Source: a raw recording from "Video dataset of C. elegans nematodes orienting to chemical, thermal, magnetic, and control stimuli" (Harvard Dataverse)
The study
The authors filmed groups of wild-type C. elegans in chemical, thermal or magnetic gradients and in control conditions, and tracked animal centroids to compare behavioural strategies.

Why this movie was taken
It is one of several repeats of the control for the chemotaxis and thermotaxis assays, with no stimulus applied. Nominally 20-30 N2 day-1 adults were placed together in a droplet at the centre of a 10 cm agar square; they can crawl away only once it is absorbed, at an unrecorded time. Single greyscale USB-microscope view, no fluorescent marker; worms are small bright curves. Only the central ~36 mm is seen, roughly 56 µm/pixel (inferred). 360 frames, 5 s apart, 0 to 29 min 55 s (inferred, no printed clock); body undulations are not resolved. Worms merge when clumped and may leave or re-enter the view. A blurred copy of each frame was subtracted and the static background dimmed, which also dims worms that stay put for nearly the whole movie and leaves dark halos around clumps. Fixed lines and marks are taken to be plate features, reflections or pen marks of unknown meaning.

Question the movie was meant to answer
Without an applied stimulus, do the worms leave the release point, when, and how are their positions and directions distributed over time?

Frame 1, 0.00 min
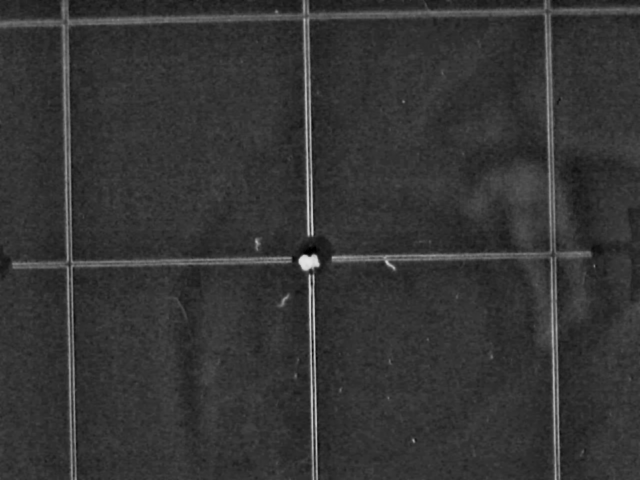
The system is a group of C. elegans young adults, each about 1 mm long, acting as independent searchers on bare agar. Each worm crawls by passing dorsoventral bends along its body-wall muscles, gripping the thin water film by surface tension. Head sensory neurons feed interneurons that set how often a forward run is interrupted by reversals and sharp omega turns. In other studies, worms removed from food first turn often and search locally, then over roughly 15 minutes suppress turning and range farther. With no gradient applied, this control asks what dispersal that internal program produces alone, and whether headings show any unintended bias.

Most of the worms are still massed at the release point, in a compact, lobed clump only about a body length across, where individuals cannot be counted. Residual liquid is probably holding them together by capillarity, because swimming worms cannot easily break a droplet's surface, though mutual contact could also contribute. Three short, curved bodies of worm size already lie outside, roughly 2.5 to 5 mm away on different sides, so escape has probably begun for a few. One frame cannot show their speed or direction of travel, and three animals are too few to reveal a directional preference.

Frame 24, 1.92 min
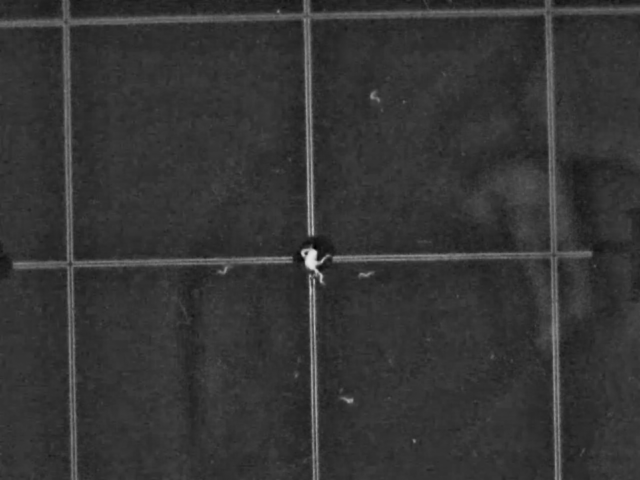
The worms outside the clump are crawling freely, confirming that escape had begun, but it remains a trickle: four animals are now clearly separate, against three at the start. The extra one probably left the clump's right side near 0.5 min, where a body pushed out beside an incoming worm. One animal then ran out on the upper right at nearly 0.2 mm/s; elsewhere worms typically cover about 0.1 mm/s, ordinary crawling for this species.

Their paths bend rather than radiate. One of the first three arced over the clump's upper side and is now heading back in from the right. Another came in on the right, slid along the clump's upper edge and left on the left side near 1.25 min, if followed correctly, so touching the clump does not always trap a worm. The farthest two, about 8 and 10 mm out, slowed in the last 20 seconds, and the farther is sharply bent, perhaps in a reversal or omega turn. Such looping fits local search, though turn rates cannot be measured here.

The clump has loosened into an irregular mass with distinct bodies projecting outward. The liquid is probably receding, so capillarity restrains them less, although shifting contacts could look similar. Headings show no shared direction.

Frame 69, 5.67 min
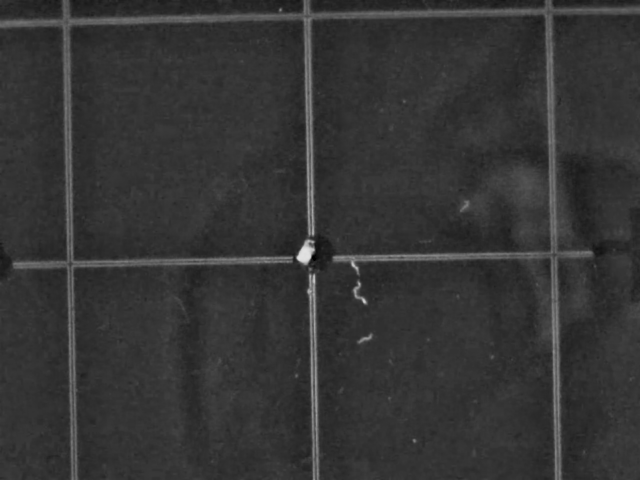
The free worms are looping around the release point rather than dispersing steadily. Four were out at 1.92 min, four stayed distinct until about 3.7 min, two were clear near 4.5 min, and five are out now. One, if followed correctly, circled below the clump at 2 to 5 mm, from the right side to the left and back. The left-hand worm returned to the clump by about 3.8 min. The widest excursion reached about 13 mm on the right near 4.67 min, then came back to 9 mm.

The animal farthest below the clump drifted inward from about 8 to 5 mm over nearly three minutes. It stayed tightly bent near 7 mm from about 3.6 to 4.1 min, so a pause explains much of its slow net pace. Another curled into a tight ring near 3.83 min, then moved off, which fits an omega turn. Three worms now lie nearly end to end right of the clump, perhaps a chance encounter.

The clump re-compacted by 2.50 min and remains a dense block with only brief projections, so the loosening I attributed to receding liquid was transient. Capillarity or mutual contact probably still holds most worms. All the visible free animals now lie to its right, but five wandering individuals are too few to indicate bias.

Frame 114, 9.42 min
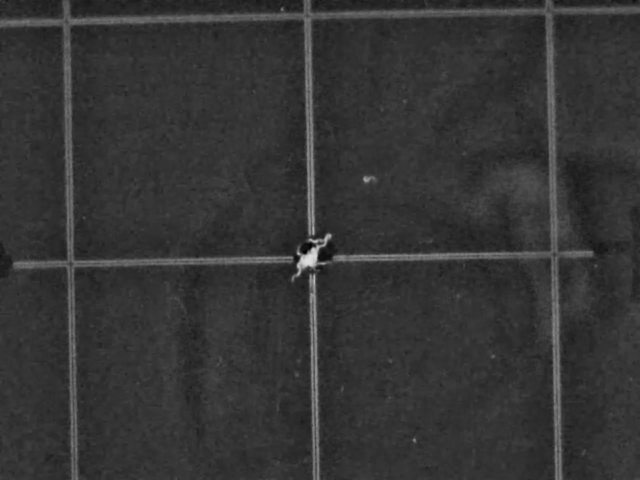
The release point is regaining worms as well as losing them, so escape is not yet one-way. The five free animals at 5.67 min, briefly six by 5.92 min, fell to one by 6.92 min, because those near the clump crawled in and merged with it between about 6.2 and 6.8 min. The remaining animal, if I follow it correctly, swept a broad arc about 12 mm above the clump, then came down its left side, closed to about 3 mm by 8.83 min and reached the clump's edge by about 9.0 min. Its fastest stretches were above 0.2 mm/s, quicker than most worms earlier. Chance looping, moisture or cues from other worms could each explain the returns.

From 8.83 min the clump opens, and bent bodies project on several sides with gaps between them. Worms are probably pushing out as the liquid film weakens, but the earlier loosening reversed, so this may too. One worm left the upper edge near 8.75 min; it is now 5 to 6 mm out and tightly bent, possibly turning. The rightward grouping at 5.67 min has gone, which argues against bias.

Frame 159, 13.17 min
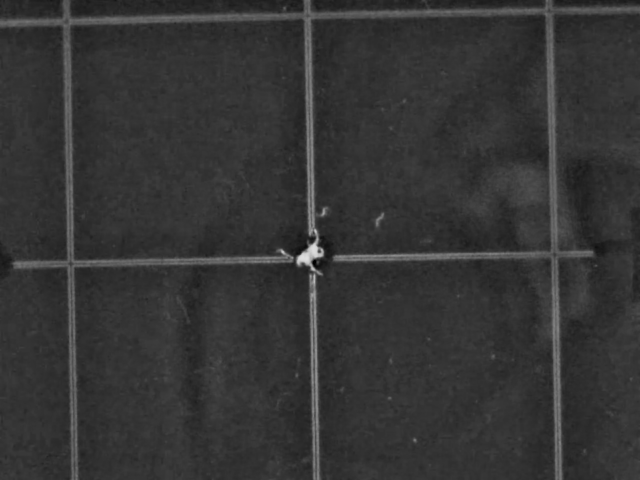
The clump takes back every visible worm and then begins releasing some again, so exchange at the release point continues without net dispersal. The lone animal that was 5 to 6 mm out straightened and crawled inward to about 4.5 mm by 10.00 min. It then passed the clump's right side, curved under it at about 0.2 mm/s and joined its lower edge near 10.6 min, leaving no free worm visible by 10.67 min.

The opening I noted at 9.42 min reversed: the clump was compact again by about 11.8 min. One worm was free by 12.50 min. Now two lie about 2.5 and 4.5 mm out on the upper right, and a third is just detaching on the left while other bodies project from the mass.

N2 carries a gain-of-function NPR-1 variant that makes it solitary (PMC3527333), which favours residual liquid as the restraint. Attraction is not excluded, because N2 hermaphrodites approach worm-made indole ascarosides even without food (PMC3254649), and neither is tested here. Three newly freed animals reveal no bias, and no switch to long-range search is visible.

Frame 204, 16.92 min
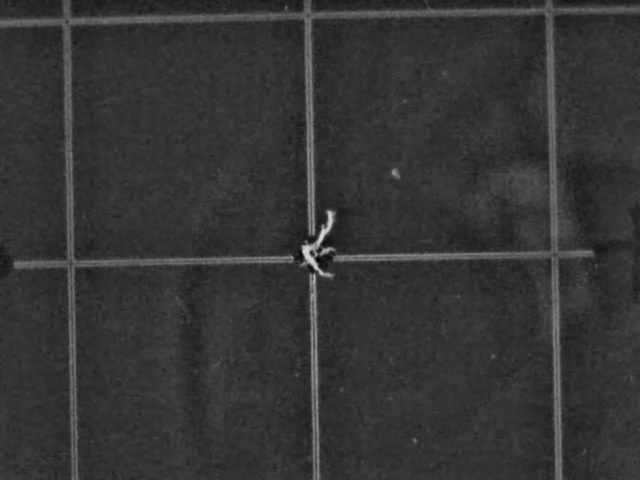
The clump is breaking open into cohesive strands, its largest change so far. It was still compact at 16.34 min, but by 16.92 min one arm reaches about 2.5 mm toward the upper right and a shorter one toward the lower right. Both are longer than a single worm, so several animals are probably crawling out aligned and overlapping. In other work, thin water films pull neighbouring worms into bundles; here the droplet may be draining to such a film, leaving worms free to crawl but still stuck together. Earlier openings reversed, so this may not be final release.

Single escapers still return. The worm freed on the left reached about 7 mm, curved back to 3 mm by 15.00 min, then probably merged. Another, if followed correctly, ran out to about 16 mm by 15.2 min, at up to 0.2 mm/s, then came back on a winding path to between 6 and 7 mm and is now tightly bent, perhaps turning. That run was long, but its return argues against a settled switch to dispersal.

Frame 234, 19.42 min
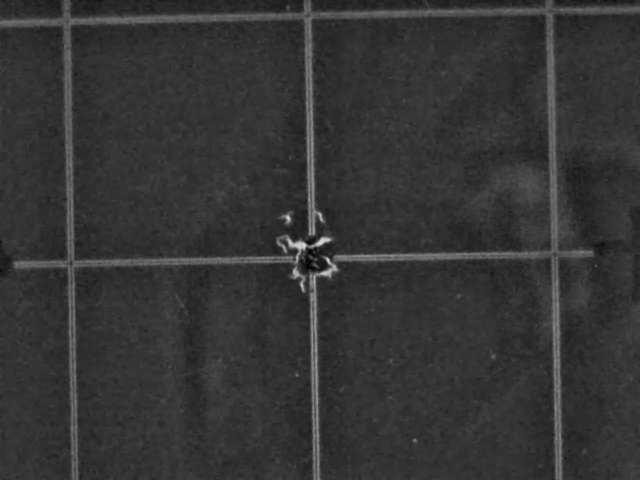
The clump is breaking up all around its edge, the broadest opening of the release point so far. The strands I described at 16.92 min were drawn back, and the mass was compact again at 18.17 min. Worms then pushed out on several sides by 18.59 min. About four were briefly free 2 to 3 mm out near 18.8 min but were drawn back in by 19.1 min. By 19.42 min the worms form a broken ring about 3 mm across around a largely vacated centre. Background subtraction darkens that long-occupied spot, so a few motionless worms could be hidden there.

So many worms moving out within about a minute could reflect a shared physical release, perhaps the last free liquid soaking into the agar, more than separate decisions to disperse. Thick segments in the ring suggest some worms remain bundled.

The wanderer, if followed correctly, came back from about 6.5 to 3 mm by 17.34 min, near 0.2 mm/s, passed above the clump to its left and probably merged by about 17.8 min. Two animals are now clearly free, both 2 to 3 mm above the centre, but the ring spreads on all sides, without clear bias. Every visible worm is still close in, so long-range dispersal is not yet shown.

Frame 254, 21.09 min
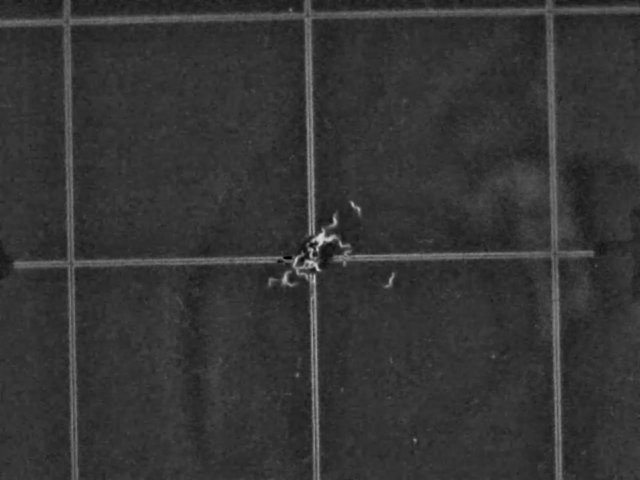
The clump has stayed open, which strengthens the idea that the droplet no longer holds the worms together. Earlier openings closed again, but no dense block re-forms here: by 20.00 min the ring is a mesh of thinner, separately bent bodies, and by 21.09 min worms again lie across the vacated centre. They are probably crawling individually on a thin film, though the thicker junctions suggest that some still overlap or adhere.

Release is still not dispersal. The two animals free above the centre are no longer distinct by 20.00 min and may have rejoined. One worm got about 3.5 mm out at lower right, then apparently turned back by 20.25 min. Several more spread rightward from 20.50 min, and now clear singles lie about 3.5 and 4.5 mm out on the right, with others detaching at lower left. Frequent turns, as in local search, probably keep them close. The right side leads slightly, but the exits keep shifting, so this is weak evidence for bias.

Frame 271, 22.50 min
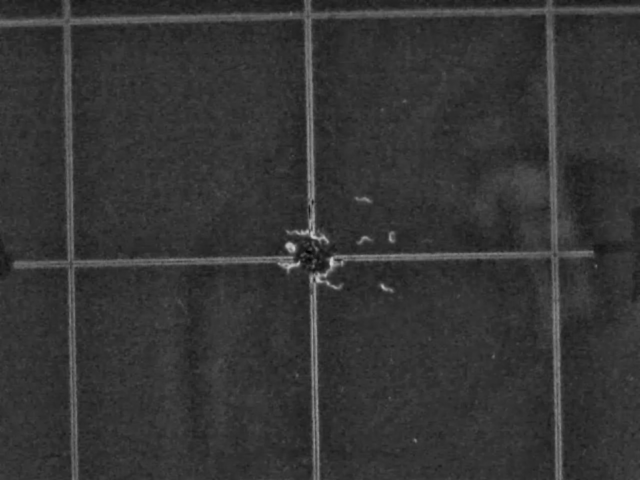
The worms now make bigger excursions from the release point but still turn back, so this is shuttling more than dispersal. By 21.59 min about seven separate animals had spread to nearly every side, the farthest near 6 mm. Those on the left were no longer free by 22.25 min, probably having rejoined. The lower-right worm, if followed correctly, reached about 7.5 mm at 22.00 min, then came back to 4.6 mm, mostly in the last 15 seconds at about 0.16 mm/s, so its return was an active crawl.

The others again form a broken ring about 3 mm across around a cleared centre. Some arcs exceed one body length, so worms there are probably overlapping or end to end. They may be following a remaining wet rim, in which case I may have dismissed the liquid too early; reversals and contact are alternatives. A compact, bright body left of centre is probably one tightly coiled worm or a tangled pair.

Four free animals, 3 to 5 mm out, all lie rightward, but the earlier all-round spread keeps the evidence for bias weak.

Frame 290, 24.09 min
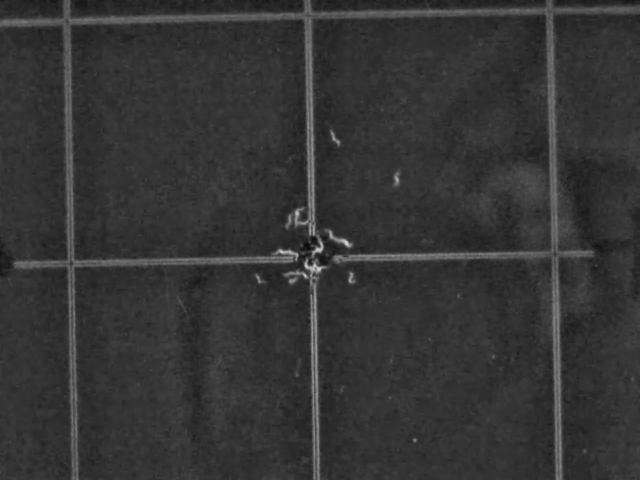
The group is exchanging worms quickly with the plate in brief out-and-back forays, with more animals outside at once but still no sustained dispersal. About seven or eight are separate now, on nearly every side. The rightward group at 22.50 min has dissolved, so I still see no stable bias.

A pair 6 to 7 mm out on the upper right at 23.00 min, if followed correctly, swept across to the upper left, reaching about 8.5 mm, then had turned inward by 23.59 min, at roughly 0.2 mm/s. One of them probably passed about 4 mm above the centre without stopping and ran out again on the upper right; a worm from nearer the centre ran out beside it, each going from about 4 to 6.5 mm in 15 seconds. These are fast crawls that curve back, so turning probably limits range more than speed does.

The compact body left of centre was gone by 22.75 min, consistent with uncoiling or separating. The ring also broke up, and worms repeatedly crossed the centre, which weakens my rim-following idea. Thick strands persist near the centre, so overlap or residual film adhesion probably still delays some animals.

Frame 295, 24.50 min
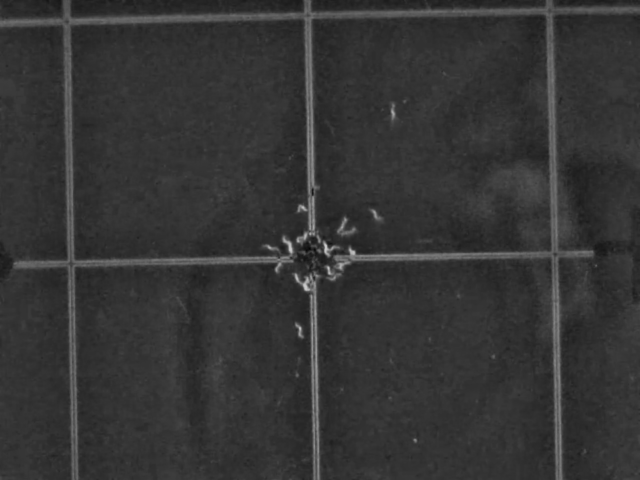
The worms are separating into individuals all round the release point, so residual adhesion is now holding few of them. The thick central strands at 24.09 min have given way to a loose wreath, about 5 mm across, of roughly a dozen or more short bent bodies around a largely vacated centre. A few thicker or V-shaped contacts remain, probably pairs touching. This weakens film adhesion as the main brake and leaves turning as the likelier one.

Two animals 6.5 to 7 mm out on the upper right converged until nearly end to end at 24.25 min, then parted. One ran outward to about 9.5 mm and the other inward to about 4.4 mm, both near 0.2 mm/s. Touch could have triggered a reversal in one, but they may simply have passed, and identity is ambiguous at contact. Another worm left the lower edge and reached 4 mm at about 0.1 mm/s.

The wreath spans all sides, without clear bias, and one outward run is not yet dispersal.

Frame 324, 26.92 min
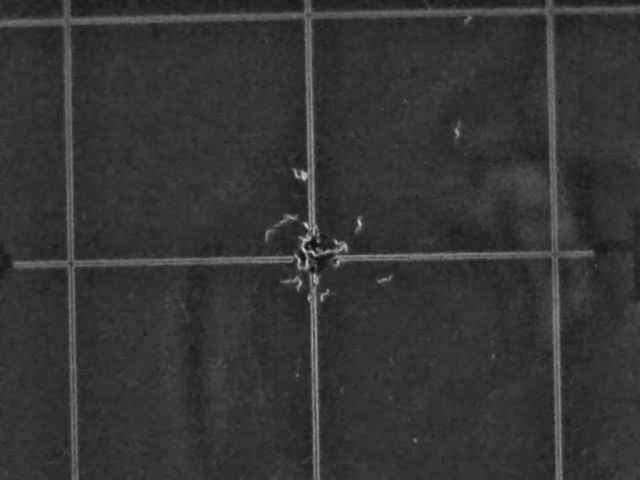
Three worms now sustain longer excursions while most of the group keeps shuttling near the release point. Two, if followed correctly, stayed mostly 8 to 14 mm out on the upper right, one nearing the top of the view by 25.67 min, and they now lie about 16 and 11 mm out. They crawl near 0.15 to 0.2 mm/s, but their paths bend. One slowed between 26.09 and 26.50 min before running outward again, while the other came in from 13 to 8.5 mm, then swung out. Less frequent turning may be lengthening their runs, though a few animals cannot show a population switch.

The third left the centre near 25.0 min and made one smooth loop: out on the left, down to about 11.4 mm by 26.1 min, across below the centre and back to within 3 mm by 26.84 min. It held about 0.22 mm/s with no visible stop, so gradual steering in one direction, not a reversal, brought it home.

Around the release point, worms keep linking and separating. A strand about 3 mm long lies across the centre at this moment; passing contact or a remaining film could produce it, and one instant cannot separate them. Nearer free worms lie on several sides, without clear bias.

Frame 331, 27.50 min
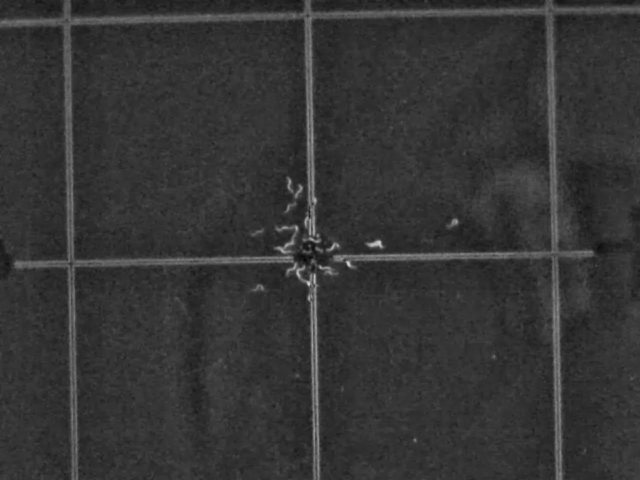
The two long upper-right excursions have now diverged, giving the clearest candidate yet for dispersal beside another return. The farther worm kept running outward and left the top of the view by 27.09 min, though it could still come back. The other, if followed correctly, crawled from about 10 mm to 7.5 mm from the release point at roughly 0.22 mm/s, then abruptly moved outward about 1 mm in 5 seconds and stalled near 8 mm. A reversal or sharp turn would fit. Both were crawling fast, so turning rather than motor vigour probably decides who gets away.

Near the centre, the strand broke up within 5 seconds. Linked bodies re-formed briefly by 27.34 min, but many short, separate worms now surround the vacated centre. Such quick linking and unlinking suggests passing contact more than lasting film adhesion. A worm above the centre also returned from about 4.5 to 2 mm. Worms occupy all sides, without clear bias.

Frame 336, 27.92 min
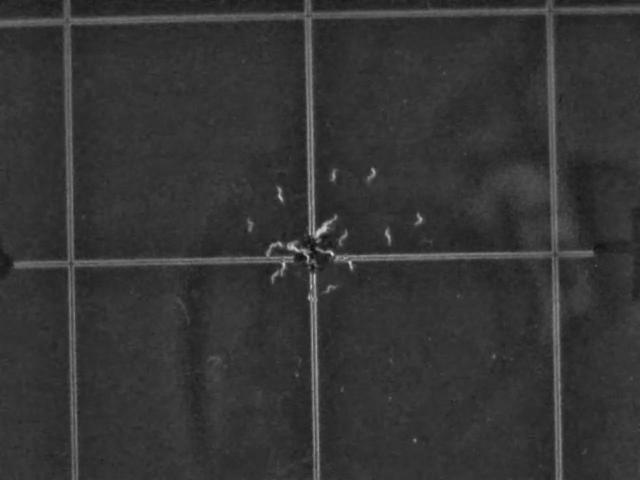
More worms are now foraying outward together, while others re-link at the release point, so exchange rather than net dispersal still dominates. By 27.92 min about six free animals lie roughly 4 to 6.5 mm out, mostly above the centre; two ended up on the upper right, still moving outward.

The worm that stalled near 8 mm on the right, if followed correctly, crawled in to about 5.5 mm within 10 seconds and met another there. One then went out to about 6.5 mm and one inward, so the apparent outward move I noted earlier did not begin a sustained escape. Touch may have caused the turn, though identities are ambiguous.

A lower-left worm ran from about 3.5 to nearly 8 mm at about 0.2 mm/s and is still heading outward. It looks faint because worms on that side of the plate have low contrast, so distant animals on the left are easily undercounted.

Near the centre, worms form a thick bundle almost 2 mm long and a linked chain leftward. Contact or film adhesion could explain both. The upward excess is brief and weak evidence for bias. The worm that left the top has not visibly returned.

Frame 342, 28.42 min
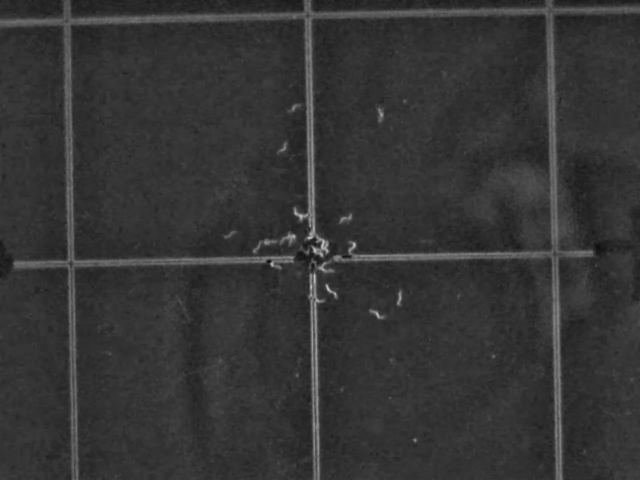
Gentle curving, as well as sharp turns, is shaping how far fast worms get. One worm, if followed correctly, ran upward from about 6 mm, bent smoothly left to peak near 8.8 mm, and is now heading inward. It held about 0.25 mm/s with no visible stop, so a slight dorsal or ventral bias in its bending, rather than a reversal, probably steers it back. Another worm ran from about 4.5 to 8.9 mm in 20 seconds and is still going outward.

The farthest visible animal is the lower-left runner. It continued past 11 mm by 28.25 min and, now faint at about 12.5 mm, is curving upward along the left side.

Others show stop-and-go control: a lower-right worm slipped back about 0.5 mm near 28.25 min, then resumed outward to 5 mm, which fits a brief reversal.

At the centre, the thick bundle opened into separate bent bodies within about 10 seconds, favouring passing contact over lasting adhesion, though bodies overlap there again.

The upward excess has softened as worms moved left and lower right, so bias remains unsupported. A body touched the top edge of the view for one frame at 28.17 min, but no sustained return of the worm that left there is visible.

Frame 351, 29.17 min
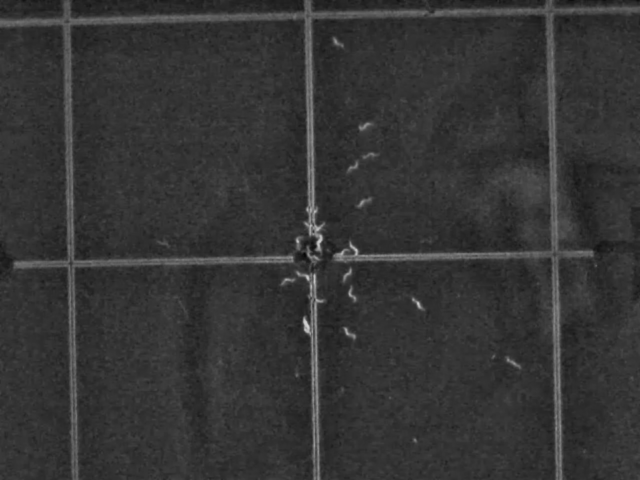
The group is now spreading farther while fewer worms sit at the release point. About nine clear animals lie roughly 4 to 13 mm out, the broadest scatter so far, and only a few bent bodies ring the vacated centre. Longer uninterrupted runs probably explain this, though one moment cannot establish a switch to long-range search.

Two long runs followed encounters. Lower-right worms met about 6 mm out at 28.50 min; one, if followed correctly, then crawled to nearly 13 mm at about 0.17 mm/s. Upper-right worms met at 28.92 min and parted: one reached about 12 mm at about 0.2 mm/s, while the other edged inward. Touch may redirect them, but identities are ambiguous.

Return continues. The left-hand runner peaked near 13 mm at 28.6 min, kept curving and is now crawling in at about 8 mm, again without a visible stop. Two upper-left worms came in to about 4 mm and are no longer distinct. Below the centre, a thick body, probably two worms in contact, moved out together. A worm, possibly the earlier escapee, re-entered at the top by 28.50 min and lingered there, sharply bent, about 15 mm out, until at least 28.92 min.

Most free worms lie rightward, but earlier asymmetries dissolved and distant worms on the left are faint, so bias remains unsupported.

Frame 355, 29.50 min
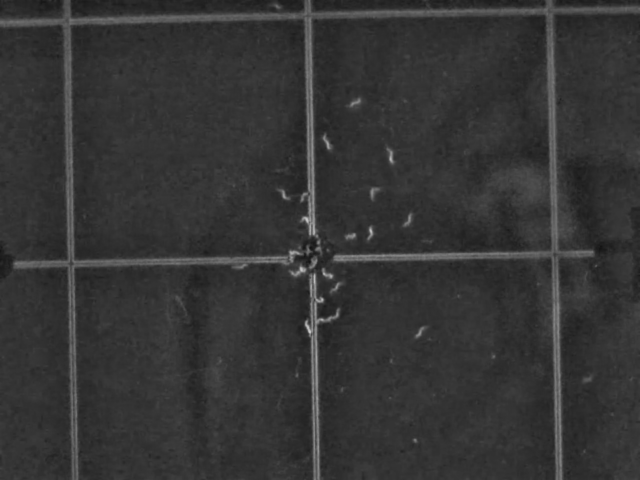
The group is now mostly outside the release point, yet fast outward runs are still balanced by equally fast returns, so it is spreading without dispersing as a whole. Roughly fifteen separate worms lie outside the central cluster, mostly within 9 mm.

The farthest lower-right worm ran from about 13 to 17 mm at 0.2 mm/s on a gently curving path, the clearest sustained outward run here. The uppermost also went outward, to about 14 mm. Meanwhile, a left-hand worm returned from 8.5 to 4 mm and a right-hand one from 6.7 to 2.5 mm, both near 0.2 mm/s. Heading control, rather than muscle drive, probably sets range.

Upper-right worms met about 5 mm out, touched for 5 to 10 seconds, then parted, one outward and one inward, if followed correctly. The thick body below the centre also split, supporting my two-worm reading; such brief contacts argue against lasting adhesion.

The upper right remains busiest, but worms also left toward the upper left, so bias is still unsupported.

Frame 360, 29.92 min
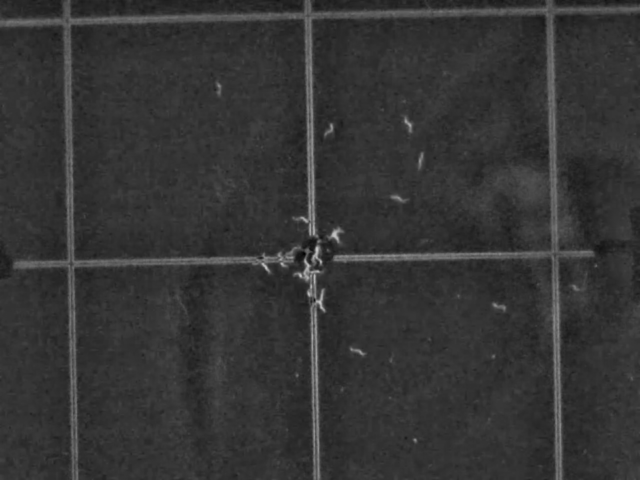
The recording ends with the worms released but still concentrated at the release point, partly because their outward runs keep bending back. My "clearest sustained outward run" at 29.50 min now looks premature. That worm, if followed correctly, arced smoothly from about 17 mm back to 15 mm, and the uppermost one swept from 14 mm in to 10.5 mm. Both held about 0.24 mm/s without visible stops, so gradual steering fits better than reversals.

Sharper reorientations also occur. One upper-right worm, about 8 mm out, shortened into a compact body, then crawled inward, as an omega turn would look. Another came in to 5 mm, then ran back out to 7 mm.

Two lower-right worms did move outward, one to about 11 mm, while several returned to the centre, forming touching groups. More than half of the visible worm material still lies within 2.5 mm, so turning far out may not be the only brake: residual moisture, contact or worm-derived cues might hold or recall animals, but none is tested.

Eight distant singles remain, seven on the right. Because earlier asymmetries dissolved and distant worms on the left are fainter, lasting bias is unproven, as is a population-wide switch to dispersal.

